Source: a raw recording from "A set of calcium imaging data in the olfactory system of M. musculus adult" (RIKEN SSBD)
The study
A collection of in vivo two-photon GCaMP recordings from sensory neuron cell bodies, their axon terminals in glomeruli, and mitral/tufted cells of adult mice. It compares activity during nasal airflow (natural breathing, artificial sniffing or continuous flow) and during odors at several dilutions.

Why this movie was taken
It is one full-field odor trial, citral 1:100 (dilution inferred from the file name), in a living, tracheotomized mouse. GCaMP3 is in mitral/tufted cells (dendrites in glomeruli, inferred). Artificial sniffing is one cycle per 0.6 s (inferred). Stimulus times are not recorded; onset near 55 s is inferred from signal timing in sampled trials of this series. Both panels show the same 509 x 509 µm field. Left: gray fluorescence. Right: dF/F against the 48-53 s mean; black no change, red +30%, yellow +80%, white +150% or more, blue -25%, cyan -50%. The 88 frames are 0.429 s apart (3-frame running mean), from 39.9 to 77.3 s of 81 s. Detector offset is not subtracted, and motion and bleaching are uncorrected. Single sniffs cannot be resolved; fast flicker or banding may be aliasing.

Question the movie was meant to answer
Does fluorescence change during the citral trial, and if so where, when and in which direction?

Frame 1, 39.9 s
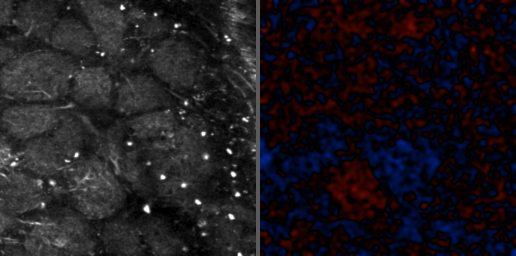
The dorsal olfactory bulb is viewed here at its glomerular layer. Each rounded, faintly fluorescent territory is a glomerulus, where mitral and tufted cells spread their apical dendritic tufts, and the darker gaps are probably periglomerular cell bodies and vessels that lack GCaMP3. Thin bright strands crossing some glomeruli are probably dendrites filled with indicator; the scattered bright spots cannot be identified from this frame.

From other work, sensory neurons expressing the same odorant receptor converge on one or two glomeruli per bulb and release glutamate onto these tufts. The resulting calcium entry brightens GCaMP3, while local interneurons inhibit the tufts and can lower their calcium. Nasal airflow alone can also drive the sensory neurons, so artificial sniffing may sustain rhythmic input before any odor. Citral should test which glomeruli are excited above that background and which are suppressed.

The bulb is now in its pre-odor state, about 15 s before the inferred onset. Most glomeruli sit near their 48-53 s reference, with only grainy noise. One strand-rich glomerulus is slightly above its reference and its neighbors slightly below. Because these weak offsets follow glomerular territories, they probably reflect separate ongoing activity in each glomerulus, although slow drift could contribute.

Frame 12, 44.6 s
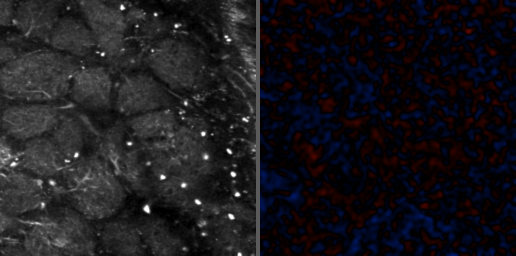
The mitral and tufted cell tufts are still at baseline, but two neighboring territories fluctuate in opposite directions. The strand-rich glomerulus fell from slightly above its reference to slightly below it by 40.8 s, while the large territory beside it rose from below to above. This contrast faded and returned near 42.5 and 43.8 s, then nearly vanished by 44.6 s. All these changes are weak, and neither territory shows a lasting gain or loss of calcium.

The reversal argues against the slow drift I allowed earlier. The contrast recurs about every 1.5 s, which is what a 0.6 s sniff cycle sampled every 0.429 s would look like through aliasing, so its apparent tempo is not the true rhythm. Probably, airflow drives both glomeruli at different sniff phases; in other work, mitral and tufted cells do differ in sniff phase. Mutual inhibition is possible, but opposite signs alone do not show it.

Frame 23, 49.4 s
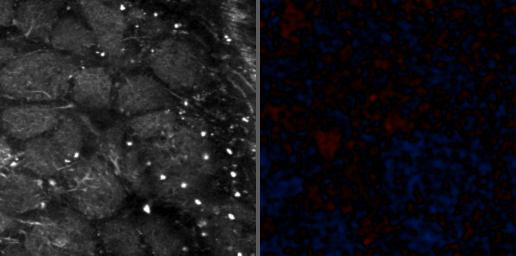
The mitral and tufted cell tufts are still in their pre-odor state, with weak fluctuations grouped by glomerulus. The large territory is above its reference at 45.5, 46.8 and 48.5 s, with a near-baseline interval around 46.3 s, and is now below it. A separate glomerulus at the lower edge of the field roughly follows the same pattern, while the strand-rich one between them dips at 46.8 s and rises at 47.6 s.

Distant territories rising together while the intervening one differs fits shared airflow drive with glomerulus-specific phases better than a simple inhibitory pair. The strand-rich glomerulus is also near its reference now while the large one is low, so the two are not strict opposites. Aliasing still hides the true timing.

A small wedge-shaped glomerulus, slightly low at 47.6 s, is now mildly raised with a sharp territorial outline. This probably reflects its own tufts' ongoing activity; the rise is too small and brief to call a response.

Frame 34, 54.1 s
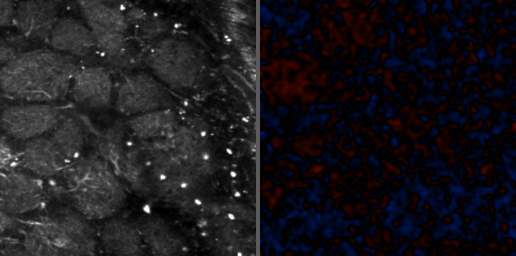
The mitral and tufted cell tufts remain in their pre-odor state: glomeruli rise and fall weakly, and none shows a sustained calcium change. The wedge-shaped glomerulus lost its rise by 50.2 s and was slightly low at 51.1 s, so that signal was a brief fluctuation in its own tufts.

The strand-rich glomerulus and the large territory still mostly move in opposite directions, as at 52.8 s, when the large one is about 4% up and the strand-rich one about 4% down. Their swings have kept a period near 1.5 s throughout, which matches a 0.6 s sniff cycle after aliasing, so airflow drive arriving at nearly opposite phases remains the best reading. In other work, mitral and tufted cells lock to different sniff phases [PMC7378796]. The three-frame average damps this rhythm roughly fivefold, so the real modulation is probably larger. Mutual inhibition is still possible, because opposite phase alone cannot exclude it. A dark territory at the lower edge, beyond the strand-rich glomerulus, is about 3% up near 51.5-51.9 s, perhaps through activity of its own.

The big oval glomerulus on the opposite side of the field, about 3% low at 50.2 s, is about 4% up now. The rise is no larger than earlier flicker, so it cannot yet be read as a citral response.

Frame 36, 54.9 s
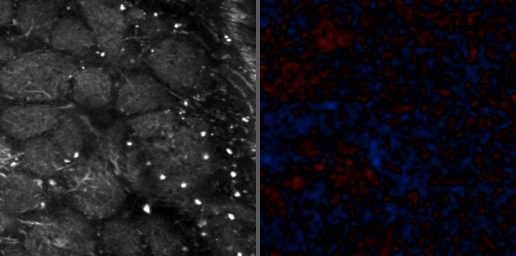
The mitral and tufted cell tufts have reached the inferred citral onset without a clear odor response, and calcium still varies weakly from glomerulus to glomerulus. The big oval glomerulus stays about 2-4% up through 54.9 s but does not strengthen. The compact, angular glomerulus near the top edge, above the oval, rises to about 5% at 54.5 s and holds, while the broad one beside it loses its 54.1 s elevation. The strand-rich glomerulus is marginally raised, and the glomerulus just below the big oval has dipped by about 4%.

These opposite signs fit continuing airflow-related or spontaneous activity, possibly with local inhibition, better than a shared odor-driven rise. The oval and the compact top-edge glomerulus are worth following, but neighboring frames share averaged data and earlier flicker was as large, so their persistence is weak evidence of early excitation.

The narrow dips along two bright strands between glomeruli could come from slight tissue movement, so they cannot be read as dendritic inhibition.

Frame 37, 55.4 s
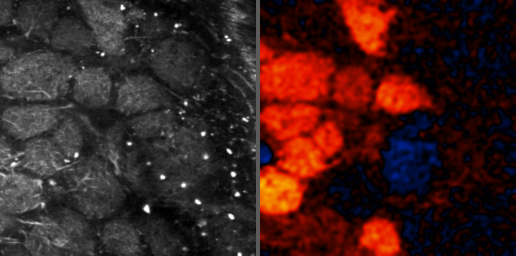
The mitral and tufted cells now respond to what is almost certainly citral. Within one frame step, calcium rises together in eight to ten glomeruli. The strongest, at the field edge beside the strand-rich glomerulus, gains about 50%, while the small round one rises only about 20% and the compact top-edge one hardly at all. The rise fills whole territories and stops at their borders, so tissue motion cannot explain it. Probably, citral-sensitive receptors drive glutamate release onto these tufts. The three-frame average likely dilutes this first jump.

The large territory falls about 7% below reference as a sharply bounded patch, and a small one at the field edge about 10%, while the strand-rich glomerulus stays near baseline. Interneurons recruited by the odor may inhibit these tufts, but both territories carried the airflow rhythm before the odor, so lost or re-phased airflow input would look the same. In other work, suppressed mitral and tufted cell calcium nearly always came with suppressed glutamate input [PMC8059884]. Whether the dip lasts will matter.

The glomerulus below the big oval, which had dipped at 54.9 s, rises about as much as the oval, so those earlier offsets did not predict the response.

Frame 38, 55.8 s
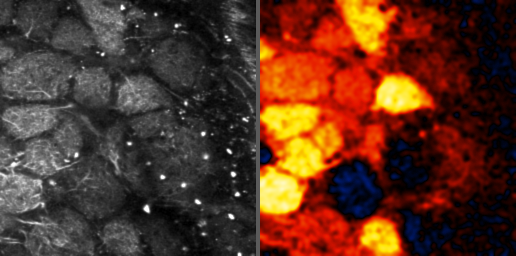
The excited mitral and tufted cell tufts are still gaining calcium steeply, and the response is becoming graded by glomerulus. The field-edge glomerulus beside the strand-rich one and the pointed glomerulus above the large territory now exceed 100%. The glomerulus below the big oval reaches about 80%, well ahead of the oval, while the small round one stays near 30-40%. Probably, citral drives their receptor inputs unequally; GCaMP3 kinetics and the running average both smooth the climb. Weaker territories join, and a diffuse rise between glomeruli may be scattered or out-of-focus light.

The strand-rich glomerulus, near baseline at 55.4 s, now falls below its reference despite strongly excited neighbors. Lateral inhibition recruited by those neighbors is plausible, though lost airflow drive remains possible. The large territory returns mostly toward baseline, so its earlier dip looks brief or is being masked by surrounding light. The small field-edge patch stays low.

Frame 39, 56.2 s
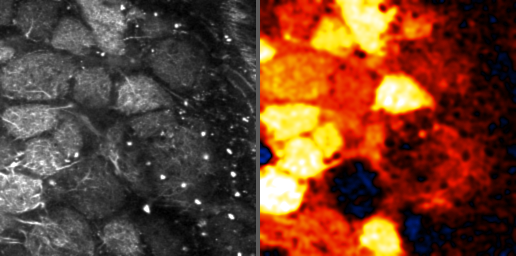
The mitral and tufted cell tufts are still gaining calcium, but the climb now differs by glomerulus. The field-edge glomerulus beside the strand-rich one reaches about 145%, close to the 150% ceiling, so further growth there would be hidden. The pointed glomerulus reaches about 125%, the broad top-edge one about 120%, and the one below the big oval and the bright lower-edge one about 110%. The small round one barely changes, at about 35%. The compact glomerulus beside the broad one more than doubles its rise, from under 40% to about 90%, after hardly responding at 55.4 s. Its later climb could mean weaker receptor input, a different sniff phase or slower recruitment through local circuits; the averaging prevents choosing.

The strand-rich glomerulus is still slightly below reference, but its suppression has become shallower and patchy. The large territory rises mildly, by about 20% in its outer part and less than 10% in its middle. Suppression may be easing, but the diffuse rise has also spread, so stray light from neighbors could be masking a persistent drop. The small field-edge patch remains about 10% low, showing that suppression has not ended everywhere.

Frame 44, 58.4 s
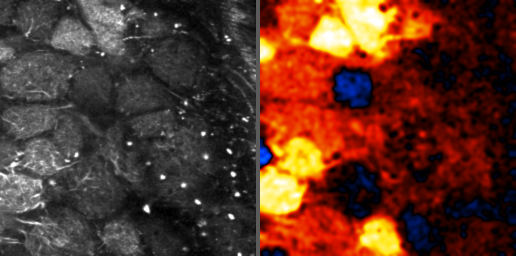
The citral response is splitting into sustained, transient and reversing glomeruli. The tufts of the small round glomerulus lose their modest rise from 56.7 s, cross their reference at about 57.5 s and sit about 12% below it, edge to edge, by 58.4 s. Their excited neighbor, the pointed glomerulus, holds above 100% until 56.7 s, then falls to about 15%, quickly at first and more slowly later, as expected if its drive drops abruptly and GCaMP3 decays.

The glomerulus below the big oval also fades, from about 110% to 40%. The compact top-edge one sits at the 150% ceiling near 57.1 s and stays high, as does the field-edge one, so citral is probably still present. The reversal could come from delayed interneuron inhibition or from receptor input falling below its resting level; receptor adaptation or depolarization block could add to the fading.

Suppression is deepest in the small field-edge patch, which has sunk steadily from about 10% to nearly 25% below reference. The strand-rich glomerulus stays within a few percent of baseline. The large territory falls from about 15% to 8% above reference as surrounding light fades, so any suppression masked by that light cannot yet be judged.

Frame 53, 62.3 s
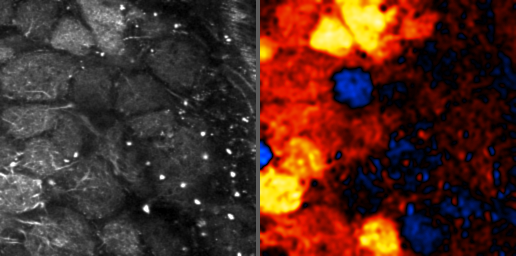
The citral response has settled into a slowly adapting pattern, with excitation waning while suppression persists. Between 58.4 and 62.3 s the tufts of the compact top-edge glomerulus slip from about 138% to 105%, those of the broad one from about 130% to 95%, and the field-edge ones from about 116% to 87%. The glomerulus adjoining the field-edge one falls further in proportion, from about 85% to 55%. These gradual, unequal declines suggest weakening receptor input or growing inhibition with odor still present. In other work, habituation of glomerular responses to prolonged odor reflected reduced peripheral input [PMC4585128]; bleaching alone would not produce such unequal fading.

The small round glomerulus deepens slightly to about 16% below reference with a sharp border, so its reversal is lasting, through sustained inhibition or lost receptor drive. The small field-edge patch is lower still, at about 27% below. Suppression also strengthens in a dark territory beside the bright lower-edge glomerulus. The strand-rich glomerulus hovers within about 4% of its reference, as if excitation and inhibition nearly balance.

The large territory now slips patchily to about 2% below reference while the far side of the field stays about 5% above: fading stray light may be exposing mild suppression, though delayed inhibition could contribute.

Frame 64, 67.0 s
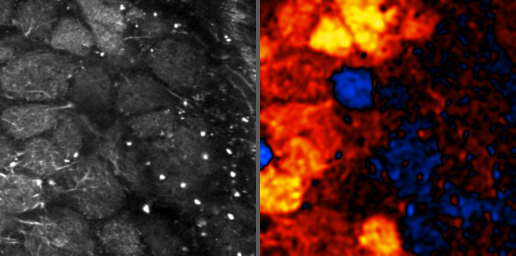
The citral response is still adapting slowly, but its suppressed side is not recovering in step. The compact top-edge glomerulus loses calcium gradually to about 85%, the broad one to about 75% and the field-edge one to about 60%, and the bright lower-edge glomerulus fades to about 55%. The big oval weakens to about 20% while the glomerulus below it holds near 35-40%, sharpening their border. Such unequal fading favors glomerulus-specific adaptation of receptor input or local inhibition, and the absence of an abrupt collapse suggests odor is still present.

The small round glomerulus has now stayed below reference for about nine seconds, at 16-17%, and the field-edge patch remains about 27% below, so whatever suppresses them is being continuously renewed, whether inhibition or a block of their usual receptor drive. In the large territory, scattered low patches merge by 64.8 s into a more continuous drop of about 5%. This supports real, mild suppression, whether newly recruited or unmasked by fading stray light; tissue toward the far edge stays about 4% above reference, making uniform bleaching less likely. The strand-rich glomerulus keeps hovering around its reference.

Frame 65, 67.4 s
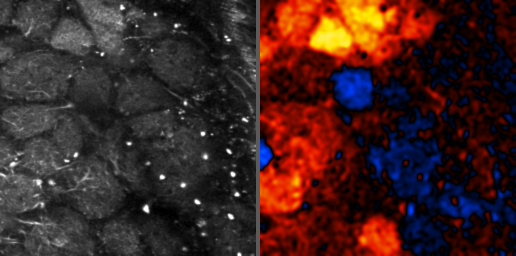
Most excited mitral and tufted cell tufts lose calcium together within one frame step, much faster than the slow adaptation seen so far. The field-edge glomerulus falls from about 60% to 36%, the bright lower-edge one from about 55% to 37%, and the big oval from about 20% to 9%. The glomerulus below the oval, which had been holding near 35%, slips to about 20%. Such a shared fall probably means that citral drive is ending, about 12 s after the response began, although one step in averaged data could also be a large fluctuation. Dimmer illumination is unlikely, because baseline tissue does not drop in step.

The two bright top-edge glomeruli behave differently. The broad one loses little, from about 76% to 67%, while the compact one does not fall at all and edges up from about 85% to 90%. Its receptor inputs may still respond to residual odor, or local activity may outlast the input.

Suppression does not lift with this loss of excitation: the small round glomerulus stays about 18% low, the field-edge patch about 26% low, and the large territory remains mildly suppressed. Interneuron output may outlast the drive, receptor drive may still be depressed, or slow GCaMP3 kinetics may delay visible recovery.

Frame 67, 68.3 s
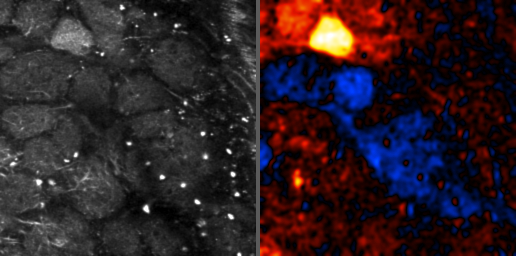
The citral response is now ending in most mitral and tufted cell tufts, but two glomeruli gain calcium as the others lose it. The field-edge and lower-edge glomeruli fall to within 10% of baseline by 68.3 s, supporting the odor-offset reading. The broad top-edge glomerulus drops to about 20%, while its compact, angular neighbor climbs in two steps to about 130%, stopping sharply at its border. A glomerulus cut off by the corner of the field, which citral had hardly excited, climbs from about 10% at 67.4 s to 33%.

These look like off-responses, since residual odor alone would not explain a rise. In other work, many mitral and tufted cell glomeruli respond less as odor grows stronger, probably through inhibition [PMC11908152], so falling citral could carry them back up. Fading odor might also relieve strongly driven sensory neurons from depolarization block or adaptation, though the corner glomerulus showed no strong excitation first.

The big oval falls through baseline to about 7% below it, perhaps through lingering inhibition. The large territory's suppression deepens to about 11% and joins a low band between glomeruli, where loss of scattered light could contribute. The small field-edge patch begins to recover, to about 17% low, while the small round glomerulus sinks slightly to 20% low, so release from suppression is local.

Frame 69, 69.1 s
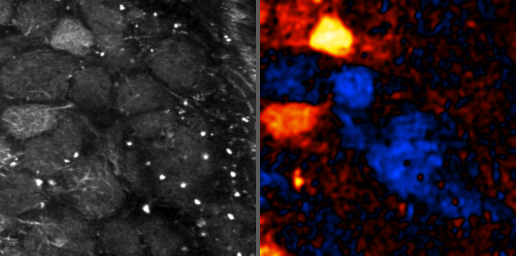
A third glomerulus now shows an off-response. The one below the big oval, which had faded to about 10% by 68.3 s, gains about 29% by 68.7 s and about 45% by 69.1 s. Its tufts brighten across the whole territory, and the bright strand at its corner, probably a dendrite entering it, brightens too. This follows the compact top-edge glomerulus by roughly a second; that one is already slipping from its peak, to about 115%. The corner glomerulus falls between them, reaching about 55% by 69.1 s.

The staggered timing argues against a shared burst of odor or airflow. Probably each glomerulus recovers at its own pace, through receptor neurons leaving adaptation or tufts being freed from inhibition at their own odor concentration.

The big oval next door stays about 7% low, while the small round glomerulus and large territory remain about 19% and 15% low. The small field-edge patch, the most deeply suppressed tuft during the odor, has returned to baseline within two seconds of the first shared fall. Release from suppression is therefore local, and slow GCaMP3 kinetics cannot explain why the round glomerulus stays low. The once strongly excited field-edge glomerulus dips slightly below reference, perhaps through lingering inhibition.

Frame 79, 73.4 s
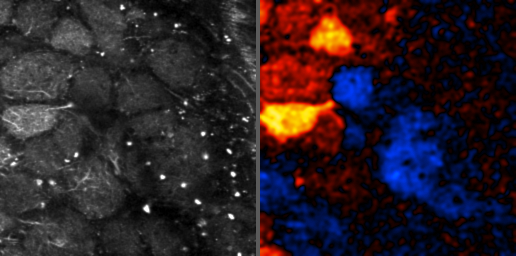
The off-response is spreading and lasting: mitral and tufted tufts below the big oval keep gaining calcium, from about 45% to roughly 70-80% by 71-72 s, then level off. The bright strand at their corner rises with them, to about 50%, which supports reading it as a dendrite serving that glomerulus. The big oval follows more slowly, reversing from about 7% below reference at 69.1 s, through baseline near 70 s, to about 20% by 73.4 s. Meanwhile the compact top-edge glomerulus declines to about 65% and the corner glomerulus to about 35%.

Elevation lasting seconds suggests renewed input rather than a brief rebound from inhibition. Probably, as residual citral falls, each glomerulus passes through its own effective concentration, as its sensory neurons leave adaptation or depolarization block or its inhibition weakens. Scattered light may add to the oval's rise, but the adjacent small round glomerulus stays about 20% low.

The large territory also remains about 15% low, and drops of 5-10% grow in the once-excited field-edge glomerulus and adjoining tissue, probably through lingering or newly recruited inhibition, although bleaching could contribute.

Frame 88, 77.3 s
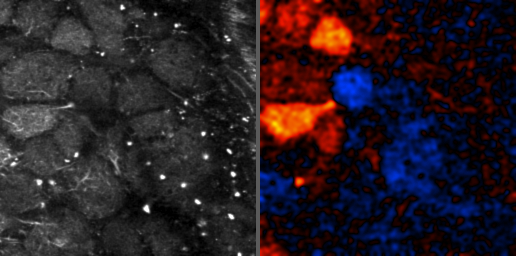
The off-responses are now waning in the mitral and tufted tufts that showed them first, while one more glomerulus joins late. The glomerulus below the big oval slips to about 50%, mostly after 75 s. The compact top-edge glomerulus falls to about 50%, the corner one to about 25% and the oval to about 10%, slowly enough to suggest dwindling input rather than an abrupt shutoff. The small wedge-shaped glomerulus tucked beneath the corner strand, which citral had excited strongly, climbs from about 10% at 74.3 s to about 20%, across its own territory while its brighter neighbor dims, so scattered light cannot explain it. Probably, its receptor neurons recover excitability later, although slow release from inhibition is possible.

The large territory stays about 13-16% low until 76.8 s and is shallower, at about 9%, only in the last frame, which is too brief to call recovery. Its local outline still favors a real loss of drive or lingering inhibition over uniform bleaching. The small round glomerulus remains about 19% low, roughly ten seconds after the inferred odor offset, while the field-edge patch recovered long before, so recovery is glomerulus-specific. The strand-rich glomerulus rises by up to 10% near 75 s, then returns to baseline, as in its earlier flicker.

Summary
Mitral and tufted cells receive sensory input through dendritic tufts in glomeruli, so GCaMP3 there reports the balance of excitation and inhibition. From 39.9 to 54.9 s, the tufts only fluctuate by a few percent, glomerulus by glomerulus, probably with airflow and spontaneous activity. At 55.4 s eight to ten glomeruli gain calcium together, and the strongest approach 150% by 56-57 s. The pointed glomerulus above the large territory fades quickly, whereas others adapt over about ten seconds. The small round glomerulus rises by about 35%, then reverses near 57.5 s and settles 16-20% below reference. A small field-edge patch sinks further, to nearly 30% below. The large territory becomes suppressed later, by about 15%.

At 67.4 s most excited tufts lose calcium together, probably at odor offset. The compact top-edge glomerulus then climbs to about 130% at 68.3 s. A corner glomerulus that citral had hardly excited reaches about 55% at 69.1 s. The one below the big oval reaches about 80% by 72.1 s; the oval and a small neighbor follow. These off-responses wane. The field-edge patch recovers by 69.1 s, but suppression persists elsewhere at 77.3 s.

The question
Yes, fluorescence changes, and the movie answers where, when and in which direction clearly for this trial. Comparing 54.9 with 55.4 s shows synchronous increases confined to particular glomeruli; 58.4 s shows strong increases beside sharply bounded decreases. The shared fall at 67.4-68.3 s is followed by selective increases through 73.4 s, and mixed signs remain at 77.3 s.

Two other citral trials of the same field repeat the onset at 55.4 s, the shared fall at 67.4 s, the three main off-responses and the suppression of the round glomerulus and field-edge patch. Two features do not repeat: the pointed glomerulus peaks near 125% here but at only 10-20% there, and the large territory drops by 15% here but by at most about 4% there. Attribution to citral is still inferred, because onset and offset are not recorded and no blank trial is shown. Sniff timing is unresolved, and the three-frame average blurs onsets. Strong peaks are partly clipped, unsubtracted detector offset makes percentages approximate, and scattered light weakens the faint, broad changes.

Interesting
The off-responses differ in timing: the compact top-edge glomerulus rises about a second before the one below the oval, with the corner one between. I am confident in the staggered rises, but not their cause. Receptor neurons may leave depolarization block as citral clears, or tufts may escape inhibition; in other work many mitral and tufted glomeruli respond less at higher concentrations [PMC11908152]. The corner glomerulus, with no strong on-response, fits simple depolarization block least well. Imaging sensory terminals across dilutions, with measured odor concentration, would separate these.

The small round glomerulus switches from excitation to suppression that lasts about ten seconds beyond inferred offset. The reversal is clear; interneuron inhibition, lost airflow drive and receptor suppression all remain possible, and in other work suppressed mitral and tufted calcium nearly always came with suppressed glutamate input [PMC8059884]. Matched terminal imaging, local GABA-receptor block and trials without airflow would test this.

Before citral, the strand-rich glomerulus and large territory mostly change in opposite directions (correlation about -0.8), with a period near 1.5 s, as expected for a 0.6 s sniff cycle after aliasing. Different sniff phases are the likely reason, with moderate confidence: the swings are small and the opposition is weaker in the other two trials. Fast imaging locked to sniffing, with the rate varied or flow made continuous, would test this.

